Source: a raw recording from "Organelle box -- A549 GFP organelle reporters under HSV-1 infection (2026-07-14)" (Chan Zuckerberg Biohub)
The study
Live A549 human lung adenocarcinoma cells, each well carrying one GFP-tagged organelle marker, were left uninfected or infected with mCherry-tagged herpes simplex virus 1 (HSV-1) at MOI 3, and imaged on a spinning-disk confocal every 3 h.

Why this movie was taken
It is one field of the uninfected control (well A6), one of 17 control fields for this marker, to be compared with 32 infected fields. No virus was added here. Top left: GFP-tagged ATP1B3, a plasma membrane marker, as a maximum projection that may not span the cells' whole depth. Top right: label-free phase, reconstructed from brightfield, one plane. Bottom left: the virus's mCherry channel, one plane. Bottom right: Hoechst (DNA), one plane. Seven frames, at 0, 3, 6, 9, 12, 15 and 18 h after virus was added to the infected wells; 0.351 µm per pixel. Cells can move, divide or detach unseen between frames. Fluorescence is shown with gamma 0.7 and fixed contrast, and the brightest parts can saturate. Bleaching, drift and focus are not corrected. Fields of one well may overlap and are not independent replicates. The field was not chosen for what it shows.

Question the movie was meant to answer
Without virus, what do the ATP1B3 signal, the cells and their nuclei look like over 18 h, and does anything change?

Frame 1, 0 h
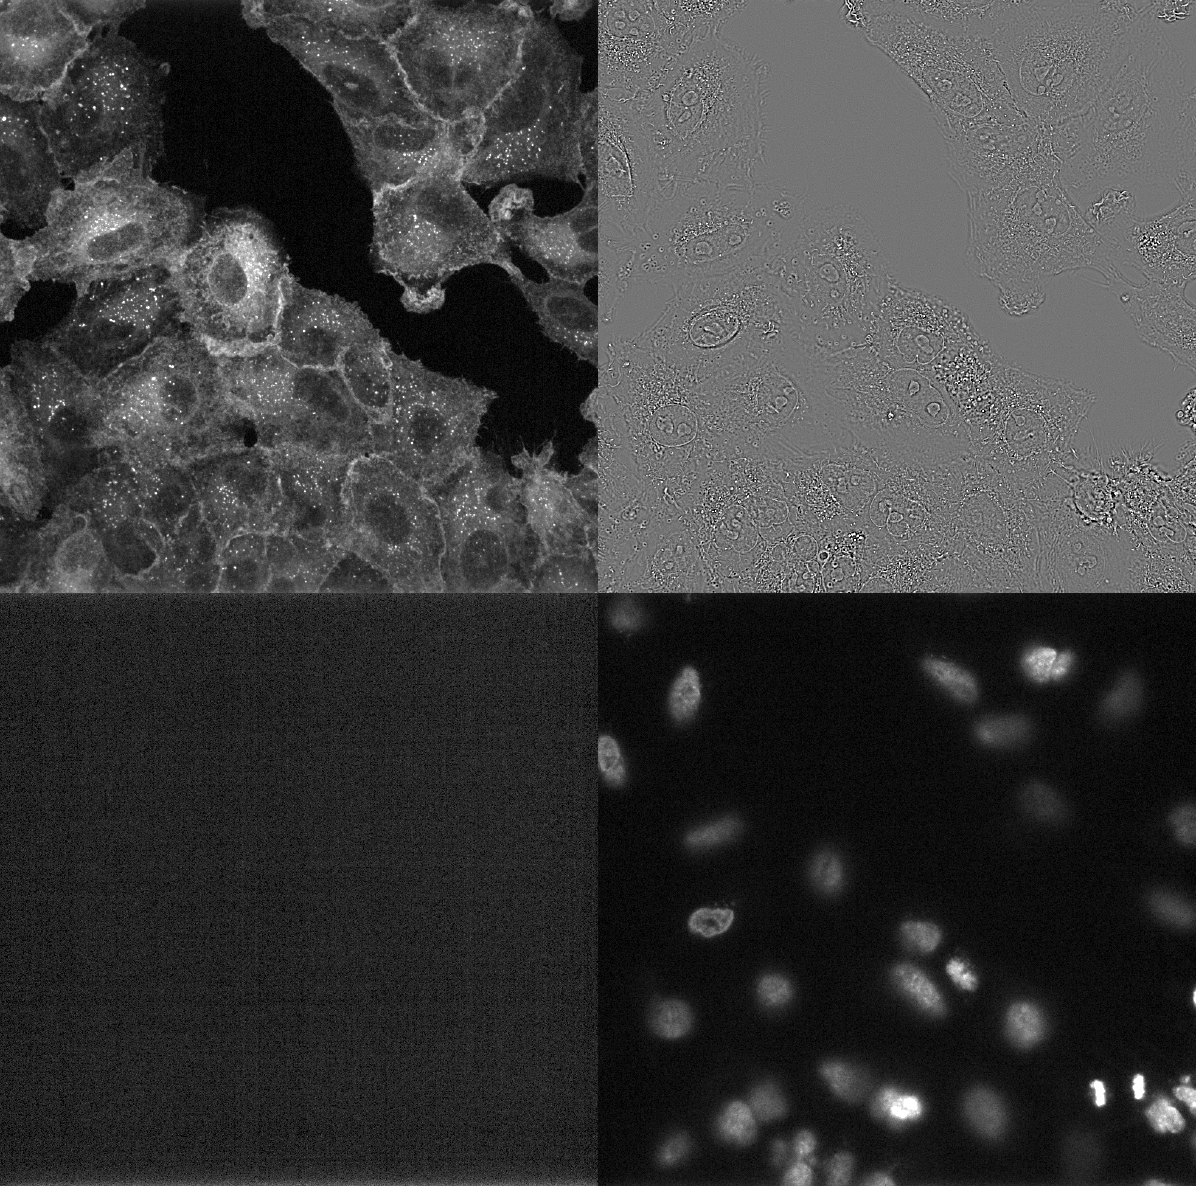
These A549 cells are lung epithelial tumour cells growing as a flat, adherent sheet, and the tagged protein is the β3 subunit of the Na,K-ATPase. From other work, β subunits help the catalytic α subunit fold and travel through the ER and Golgi to the plasma membrane, where the pump exports three Na⁺ for two K⁺ and so sustains ion gradients and cell volume. HSV-1 would be expected to disturb membrane traffic, cell shape and nuclei; this uninfected well shows what growth, crowding and repeated imaging do by themselves.

The cells now look mostly healthy and well spread. ATP1B3 traces their borders, strongest where neighbours' membranes meet or fold, and also fills perinuclear areas and scattered puncta, probably secretory and endosomal or lysosomal pools. Expression differs between cells. The sheet is subconfluent, and cells beside the cell-free gap extend ruffled or spiky edges into it, so they have room to spread.

Most nuclei are smooth ovals, with nucleoli visible in phase. Two compact, parallel DNA bars in a rough-edged cell at the gap's lower end suggest anaphase or telophase. A small, bright, clumped nucleus in the sheet could be mitotic or dying. The mCherry channel holds only background, as expected without virus.

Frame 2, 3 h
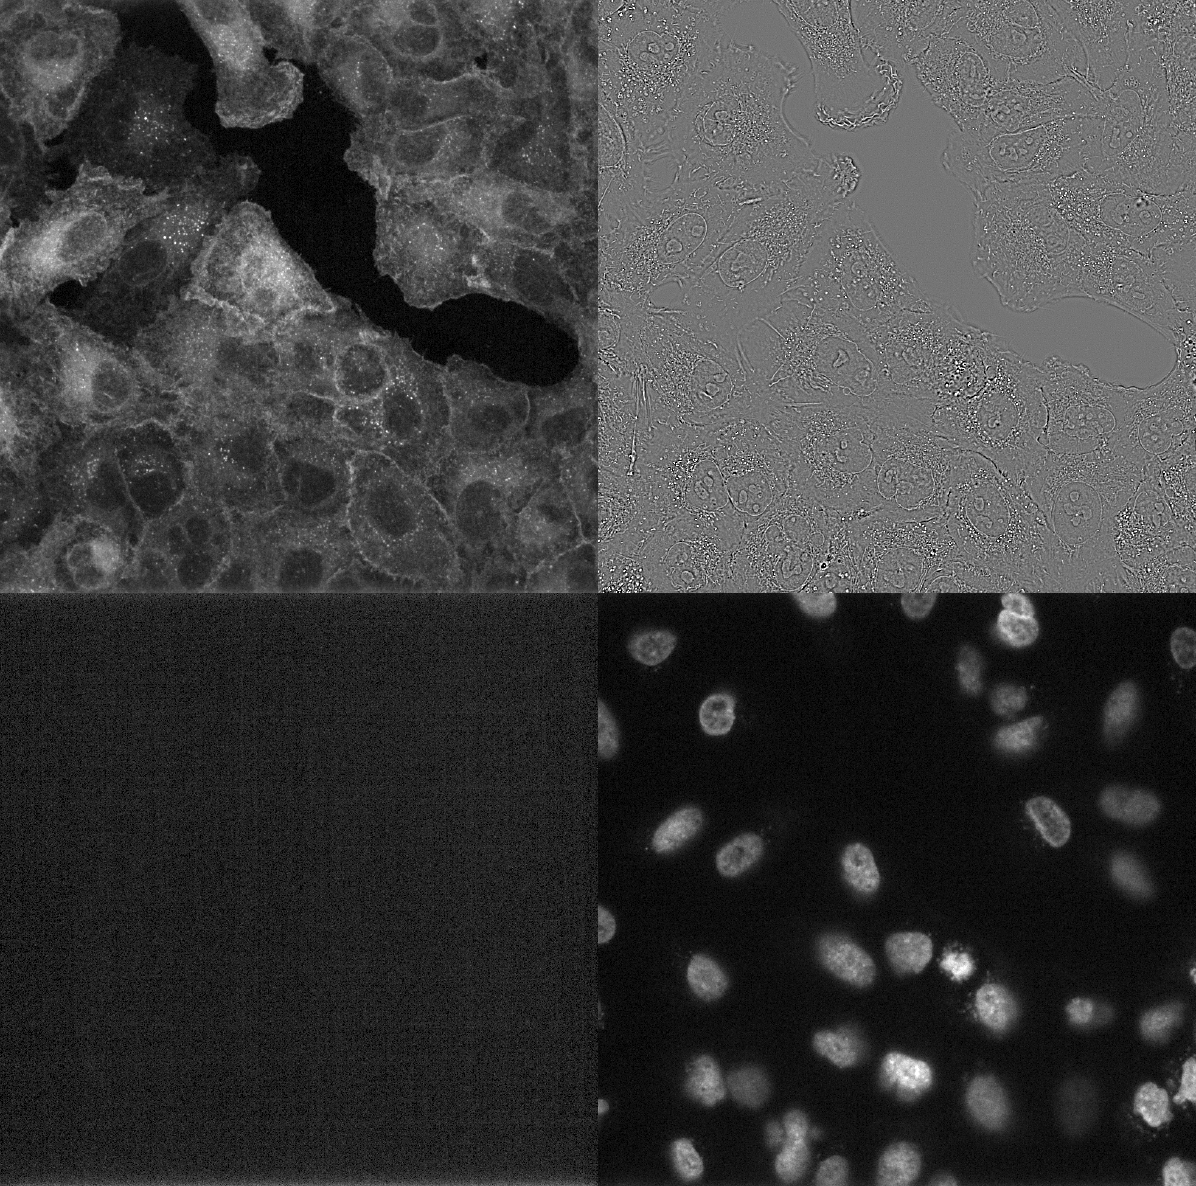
The sheet is closing its gap as border cells spread and migrate into the free space, and the cell-free area falls from about 19% of the field to 10%. A cell has pushed in from the top behind a broad, ruffled lamellipodium, while cells at the gap's lower end have joined across it, leaving a smooth, concave edge. Such an edge would fit actomyosin tension between neighbours, though actin is not labelled.

The paired DNA bars are gone, and interphase nuclei now lie in flattened cells close by. This supports the earlier reading of anaphase or telophase, and two of these nuclei are probably the daughters, although 3 h sampling cannot prove lineage. By contrast, the small clumped nucleus stays bright and ragged in nearly the same place. Ordinary mitosis usually takes about an hour, so it is more likely dying or arrested.

ATP1B3 still marks borders, but its bright puncta have fallen by about 70% per cell-covered area while the typical signal across the cells dropped only about 10%. Uniform bleaching therefore cannot explain the loss alone. Other uninfected fields show the same early fall, so it is probably a shared response to handling or imaging, such as reduced endosomal or lysosomal cargo; selective bleaching of puncta or a focus change remains possible. The mCherry channel stays at background.

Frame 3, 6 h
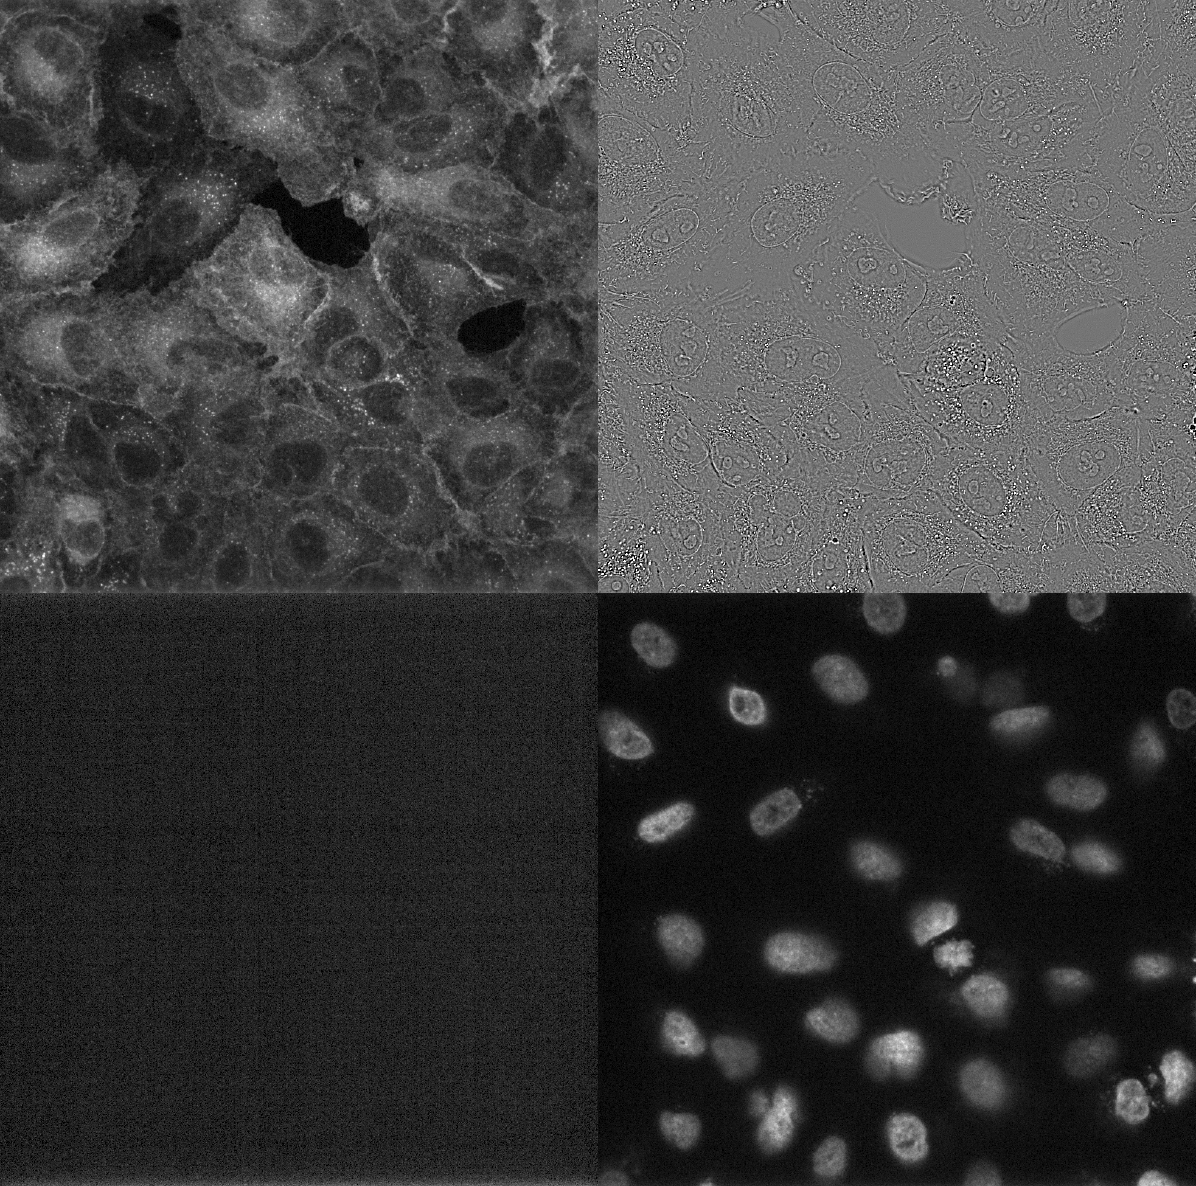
The sheet has nearly closed its gap, now reduced to two main islands of free space as cells advance from both sides. The cell that entered behind the broad lamellipodium has moved its nucleus into the field and keeps a ruffled front at the central island. The other island is oval with a smooth rim, still consistent with contractile tension between neighbours. No clear anaphase is visible, so spreading and migration probably explain most of the closure. ATP1B3 forms bright seams where some cells now meet, as expected if membranes are apposed, folded or overlapping.

The clumped nucleus persists inside a rounded ATP1B3 outline, and the nearest nucleus has a flattened face toward it, probably from pressure. Its projections now resemble condensed chromosome arms, making prolonged mitotic arrest more plausible, though a dying or engulfed cell remains possible. One weakly expressing cell's bright-rimmed nucleus looks pointed in the DNA plane but has not shrunk, at about 150 µm² as before, and phase shows a larger, smooth oval around it. The plane probably cuts a nucleus that is tilting or reshaping as the cell spreads, which gives no sign of pyknosis. The mCherry channel remains at background, so infection does not explain these changes.

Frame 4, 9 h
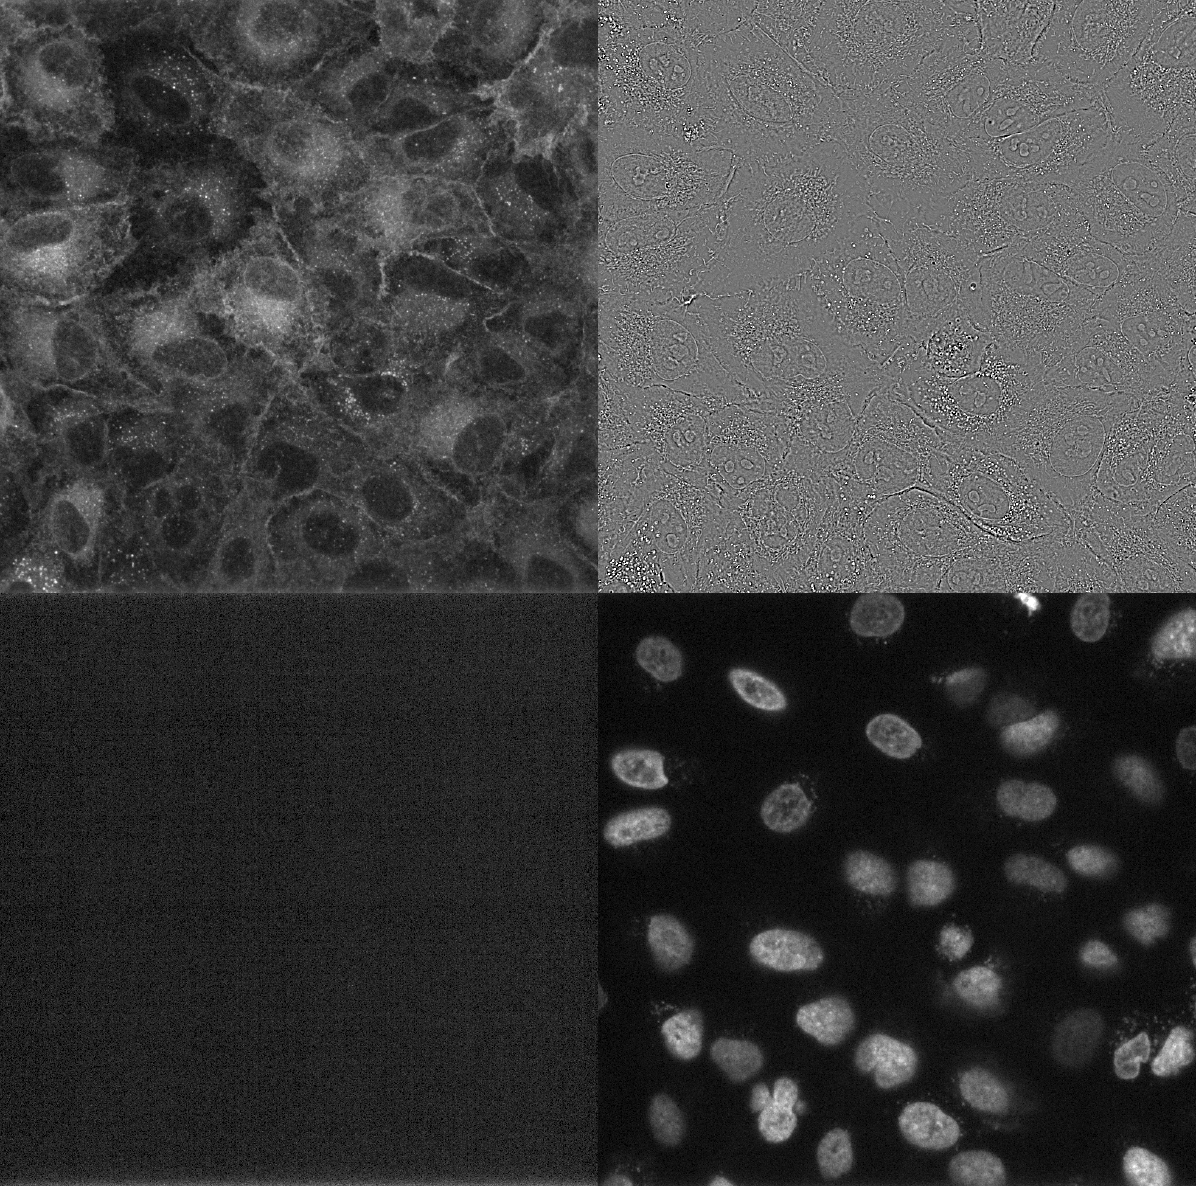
The sheet has sealed its remaining free space: both cell-free islands are gone and ATP1B3-marked membranes meet across them. The cell with the ruffled front carried its nucleus toward the former central island, so migration and spreading clearly contributed. Thin ATP1B3 seams now cross the healed region, fitting new neighbour contacts.

The clumped nucleus has lost its arm-like projections and looks more compact and rounded, with fine DNA specks around it. Partial decondensation after a failed mitosis would fit, as would continued degeneration. The neighbouring nucleus has shifted away and lost its flattened face, supporting local pressure.

The pointed nucleus is now a longer, smooth ellipse, its area in the DNA plane up from about 150 to 200 µm², as expected if the cell is flattening and its nucleus with it. At the upper edge, an ordinary nucleus has been replaced by very bright, compact DNA, probably mitotic chromosomes, though pyknosis is possible. Lobed and notched nuclei occur here too, with mCherry still at background, so nuclear irregularity alone cannot indicate HSV-1.

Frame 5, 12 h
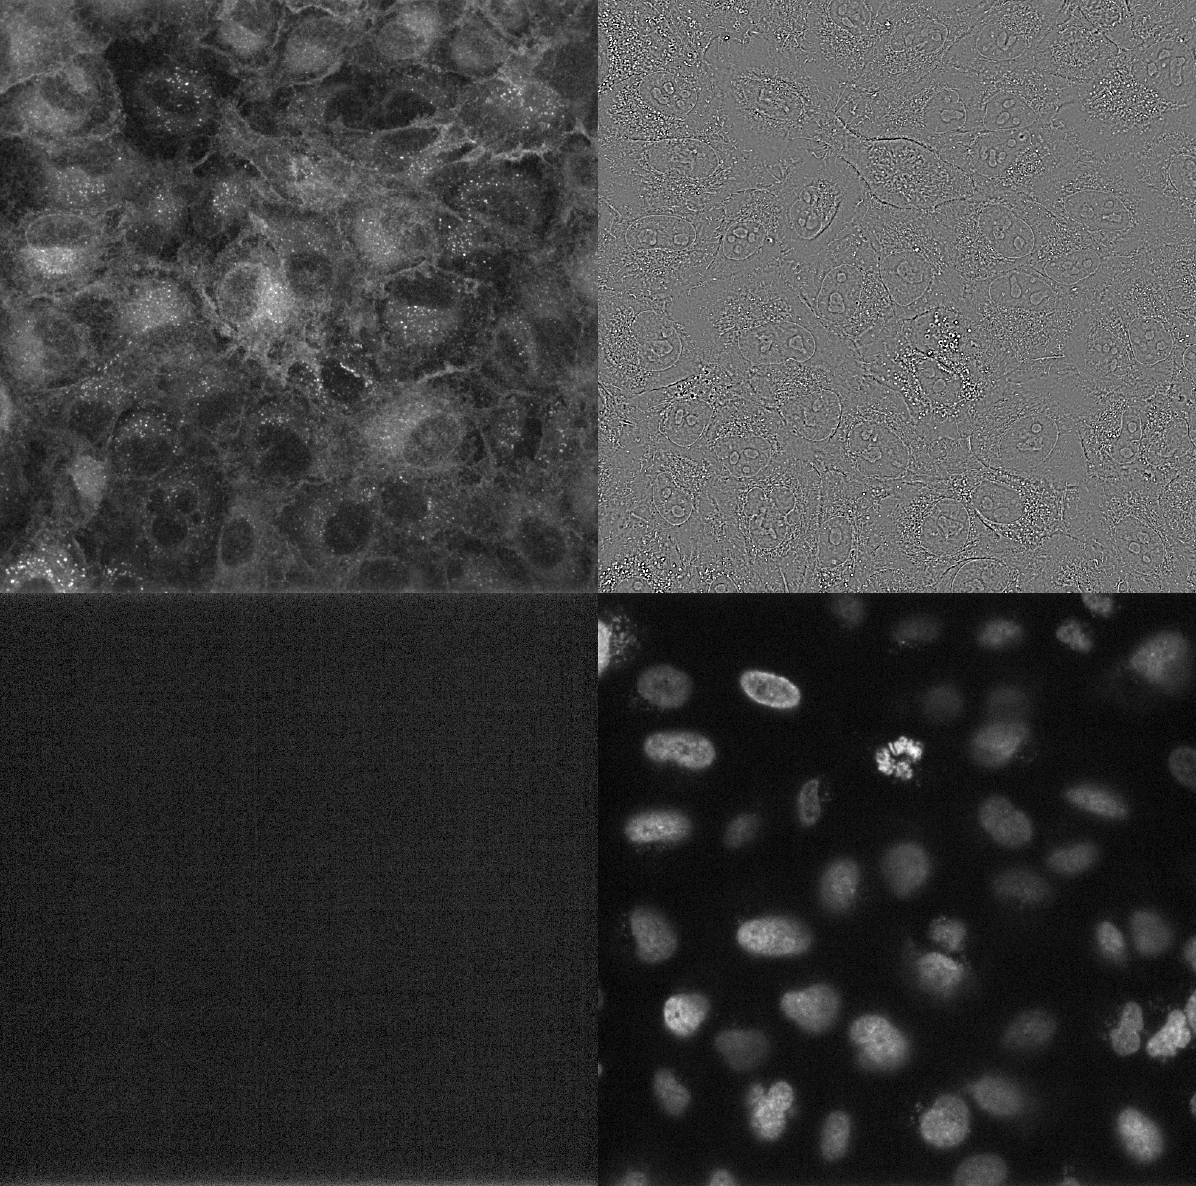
Cells keep cycling in the now closed sheet. Near its centre, the cell that crossed the gap has probably entered mitosis: its bright-rimmed interphase nucleus has given way to a ring of condensed chromosomes, which fits prometaphase, when chromosomes gather around the forming spindle. The cell still looks elongated in phase, so rounding is incomplete.

Divisions were probably also completed in this interval. In a weakly expressing cell, one large nucleus of about 260 µm² has been replaced by two of roughly 80 and 110 µm², one of them crescent-shaped, each beside its own cluster of ATP1B3 puncta. At the upper edge, two smaller nuclei with separate ATP1B3-rich perinuclear pools lie where one large nucleus was. Nearby the very bright DNA is gone and two small, irregular nuclei could be its daughters, favouring mitosis over pyknosis. Lineage is unproven in each case.

The long-lived clumped nucleus has become dimmer, in a cell crowded with vesicles. A different nucleus from the one pressed at 6 h now abuts it with an indented face, so close contact can deform more than one neighbour.

ATP1B3 puncta have recovered only slightly and remain far fewer than at 0 h. Changing endosomal or lysosomal load is possible, but many nuclei are blurrier, so focus may contribute. mCherry stays at background.

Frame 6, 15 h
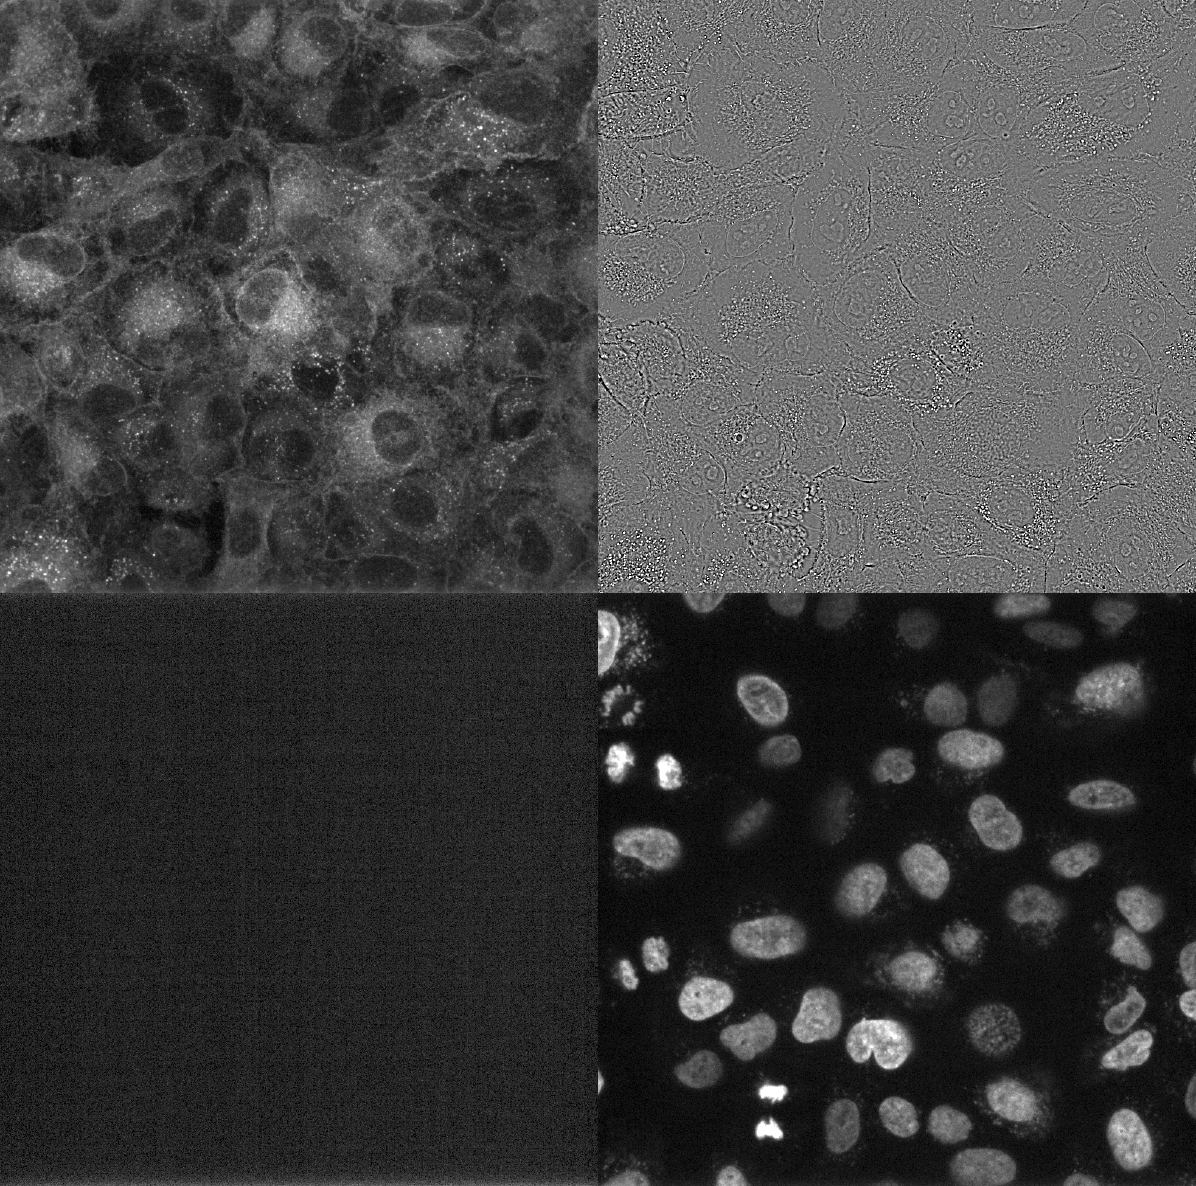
Division is now conspicuous in the closed sheet. Where a lobed nucleus lay at 12 h, two very bright, parallel DNA bars now mark anaphase or early telophase. The cell around them is blebby in phase, as expected from a contractile cortex during division, and narrow cell-free slits have opened beside it, probably as it rounded and pulled on its neighbours. The lobed nucleus thus probably did not prevent mitosis. Near the left edge, two pairs of small, compact nuclei fit daughters leaving mitosis, and an open ring of condensed chromosomes suggests another prometaphase. A finely granular nucleus, now round and larger, may be entering prophase. Lower in the sheet, two nuclei of about 140 µm² lie where one of about 210 µm² was, fitting another division since 12 h. This clustering could be chance.

The central chromosome ring from 12 h is gone; small nuclei nearby could be its daughters, but lineage remains unproven. The long-lived clumped nucleus is still present, rounder and dim, while the nucleus that abutted it at 12 h has moved off and lost its indentation, supporting reversible pressure. Another nucleus shows a deep cleft, but ATP1B3 outlined an indentation there by 6 h, so the cleft is not new.

Interphase nuclei are sharper, so improved focus probably reveals some of this detail. mCherry stays at background.

